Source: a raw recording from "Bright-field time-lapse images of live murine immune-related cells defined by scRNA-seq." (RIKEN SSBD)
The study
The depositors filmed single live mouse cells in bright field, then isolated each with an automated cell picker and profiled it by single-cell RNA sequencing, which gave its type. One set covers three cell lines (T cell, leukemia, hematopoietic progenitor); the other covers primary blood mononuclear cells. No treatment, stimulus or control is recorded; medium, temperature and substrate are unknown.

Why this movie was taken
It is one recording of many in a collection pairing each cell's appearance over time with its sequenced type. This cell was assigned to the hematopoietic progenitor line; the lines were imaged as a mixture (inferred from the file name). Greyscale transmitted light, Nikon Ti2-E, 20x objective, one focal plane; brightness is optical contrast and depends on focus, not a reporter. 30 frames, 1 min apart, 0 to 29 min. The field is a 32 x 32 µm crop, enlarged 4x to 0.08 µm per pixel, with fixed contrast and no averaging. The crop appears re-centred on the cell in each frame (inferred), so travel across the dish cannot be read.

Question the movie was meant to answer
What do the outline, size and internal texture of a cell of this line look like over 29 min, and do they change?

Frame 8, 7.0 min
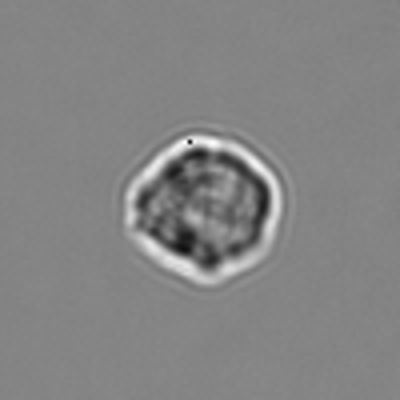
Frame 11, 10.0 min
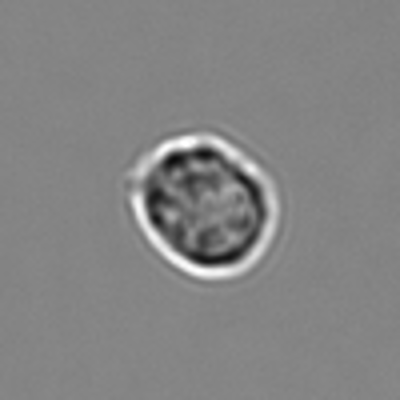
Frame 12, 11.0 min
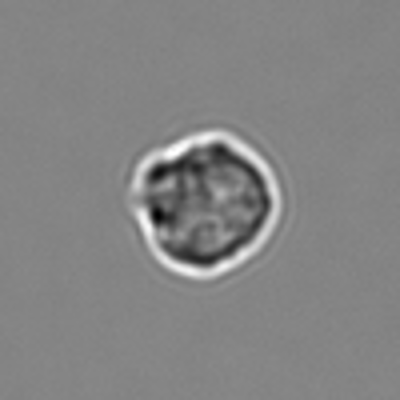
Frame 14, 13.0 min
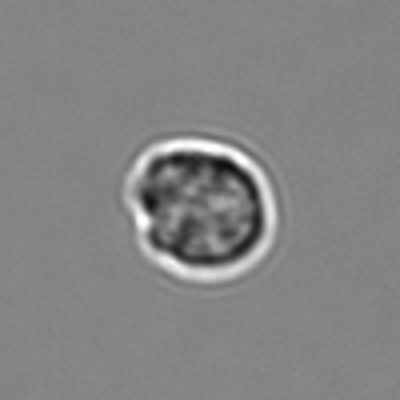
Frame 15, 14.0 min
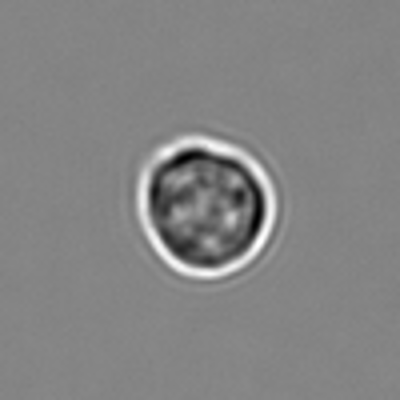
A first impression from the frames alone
One pole stays irregular before, during and after the run: possible hidden polarity in a cell that looks unpolarised. The notes treat each protrusion as separate and find no lasting front or rear. Across the whole movie, the main lobe, nub, corner or rim break lies in the same broad sector of the field from 7 to 24 min, with 14 min as the clearest gap. The opposite margin is mostly smooth apart from the two-cornered shape at 15 min. The irregular pole is present about 7 min before the 35 µm run, trails during it, and is still the protruding side for about 5 min afterwards. Before 7 min and after 24 min, the irregular sites are scattered around the cell. In migrating leukocytes a contractile uropod marks a persistent rear, so this progenitor may hold a rear-like cortical domain for many minutes and use it for translocation only briefly. Alternatives are a sticky contact on one side, steady flow setting the direction, or chance over a few events.

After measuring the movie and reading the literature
Blood progenitor keeps one rough side; cause untested
In one blood progenitor cell the same side of the outline stayed rougher for about 17 minutes, including a short trip away from that side, but all four progenitor cells filmed travelled in nearly the same direction, so the cell may have been carried along and these images cannot show that it has a hidden rear end.

What cannot be tested comes first. Polarity needs a uropod marker, and drift needs inert beads or the full field; neither exists here. The claim rests on one cell and one displacement.

The run is real. The faint background moves as the crop follows the cell, and aligning it gives about 34 µm down and right between 14 and 18 min, with self-consistent shifts.

The irregular flank is partly confirmed. Fine outline roughness is shifted to the side away from travel before, during and after the run (share 0.67, 0.65, 0.68), but not before 7 min (0.48) or after 24 min (0.42). At two of three segmentation thresholds this beats randomly rotated blocks on any axis (p at most 0.009); at the third p is 0.009-0.089. None is corrected for choosing the window after seeing it. The largest single protrusion tells less: it lies upstream in 8 of 8 frames before the run, 2 of 4 during it and 3 of 6 afterwards, and is not significant once all windows and 2-4 min of memory are allowed (p 0.06-0.23). The cell is nearly round at 14 min and has a downstream corner at 15 min. The dent is on the left already before 7 min, so the onset is not sharp.

The interpretation cannot be decided. Against self-directed polarity, 4 of 4 progenitor cells on four plates travel at 33-57° (p=0.001). Two of them are smooth and straight-moving, and have no persistent rough side. One stops and restarts as this cell does. Passive drift of weakly attached cells is the simplest inference. Against pure drift, 2 of 2 cells of other lines do not share it, and one neighbour stayed still while the progenitor beside it moved (one frame). These could simply be attached. The third progenitor, p1_23, carries a large body that follows the upstream side (p=0.001), which shows the test finds a visible trailing structure. That cell may be crawling with a uropod or dragging something.

An attached flank before release would make the upstream side irregular, but does not by itself explain why it remains so afterwards. Uneven rim brightness may also contribute: dents and weak rim coincide in p9_45. There is no projection or averaging, and re-centring does not rotate the image.

The record is silent, and no paper was found. Round leukemia cells with polarised surface markers and pre-set flotillin caps in resting blood cells are known. What is left as new is one unlabelled mouse cell whose rough flank outlasts one displacement, with the cause untested.

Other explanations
1. Lasting rear-like cortical domain (first reader): about 22%. For: roughness share 0.67, 0.65, 0.68 upstream before, during and after the run; lobe upstream in 8/8 frames before it. Against: 1 cell, 1 event; absent in 2 of 2 smooth moving progenitors; lobe wanders in the run; round at 14 min and downstream corner at 15 min; direction shared with other cells.
2. Optics or segmentation: about 15%. For: the weakest rim in main lies on the left in much of frames 9-18, and a weak rim can indent the thresholded outline; in p9_45 dents (34°) and the weakest rim (42°) coincide in frames 8-25, and rim asymmetry is also steady in p8_43; main's dent result depends on threshold. Against: lobes are plain by eye, and roughness holds at three thresholds.
3. Chance, with window chosen after seeing it: about 10%. For: protrusion scan p up to 0.23. Against: roughness p <=0.009 at two of three thresholds, uncorrected for window.
4. Active migration of all four progenitors along a common cue: about 3%.

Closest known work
Nearest, opened: PMC7010256. In control cultures of CLL cells 12.8% and 5.2% (two patients) were spherical yet had polarised CD50/CXCR4, so hidden polarity in a round cell is described. Differs: human leukemia cells, stained, not the outline of one cell over time.
PMC2794375 (opened): flotillins already asymmetric in unstimulated leukocytes; in live CD34+ cells flotillin-2 stays at the uropod during migration. Differs: markers and overtly polarised cells.
PMC11355451 (opened): stage drift and jitter in multi-sample time lapse; background for the control only.
Abstracts only: PMC4328143, contractility fluctuations switch zebrafish progenitors to polarised motility; PMC10651737, PMC6527389, PMC13741953, leukocytes and the KG-1a line migrating against flow.
Left as new: only one unlabelled mouse progenitor-line cell whose rough flank outlasts one displacement; no mechanism.

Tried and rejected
My first reading, that the persistent side lasts only to 14 min, was too strong: it rested on the single largest protrusion, and the roughness test contradicted it. Texture as a rotation marker: zero-rotation correlation 0.27, best-rotation 0.44 in main, too weak to tell rolling. Other scan results in main: roughness-peak scan p=0.06 uniform, 0.34 shuffle; corner 0.20 and 0.11; weakest rim 0.04 and 0.005. Outline correlation in frames 8-25 falls 0.45, 0.15, 0.00 at 1-3 min. Dents also cluster in p9_45 (p 0.008-0.17 at thr 12, 0.008-0.04 at thr 20) and not reliably in p8_43, so dents alone are weak evidence. Neighbour check in p8_43 worked for frame 3 only (neighbour -6.9, -4.6 µm; crop +7.0, +4.8); template jumped in frames 2 and 4, and a retry by segmentation was unusable because it caught the target. Thr 30 fails in several frames. Processing: 4x bicubic enlargement limits detail below 0.32 µm, lobes are 0.3-1.0 µm; there is no projection, averaging or dropped frame. Re-centring removes travel but does not rotate the image; one-minute sampling can hide turnover, and a 32 µm crop hides neighbours.

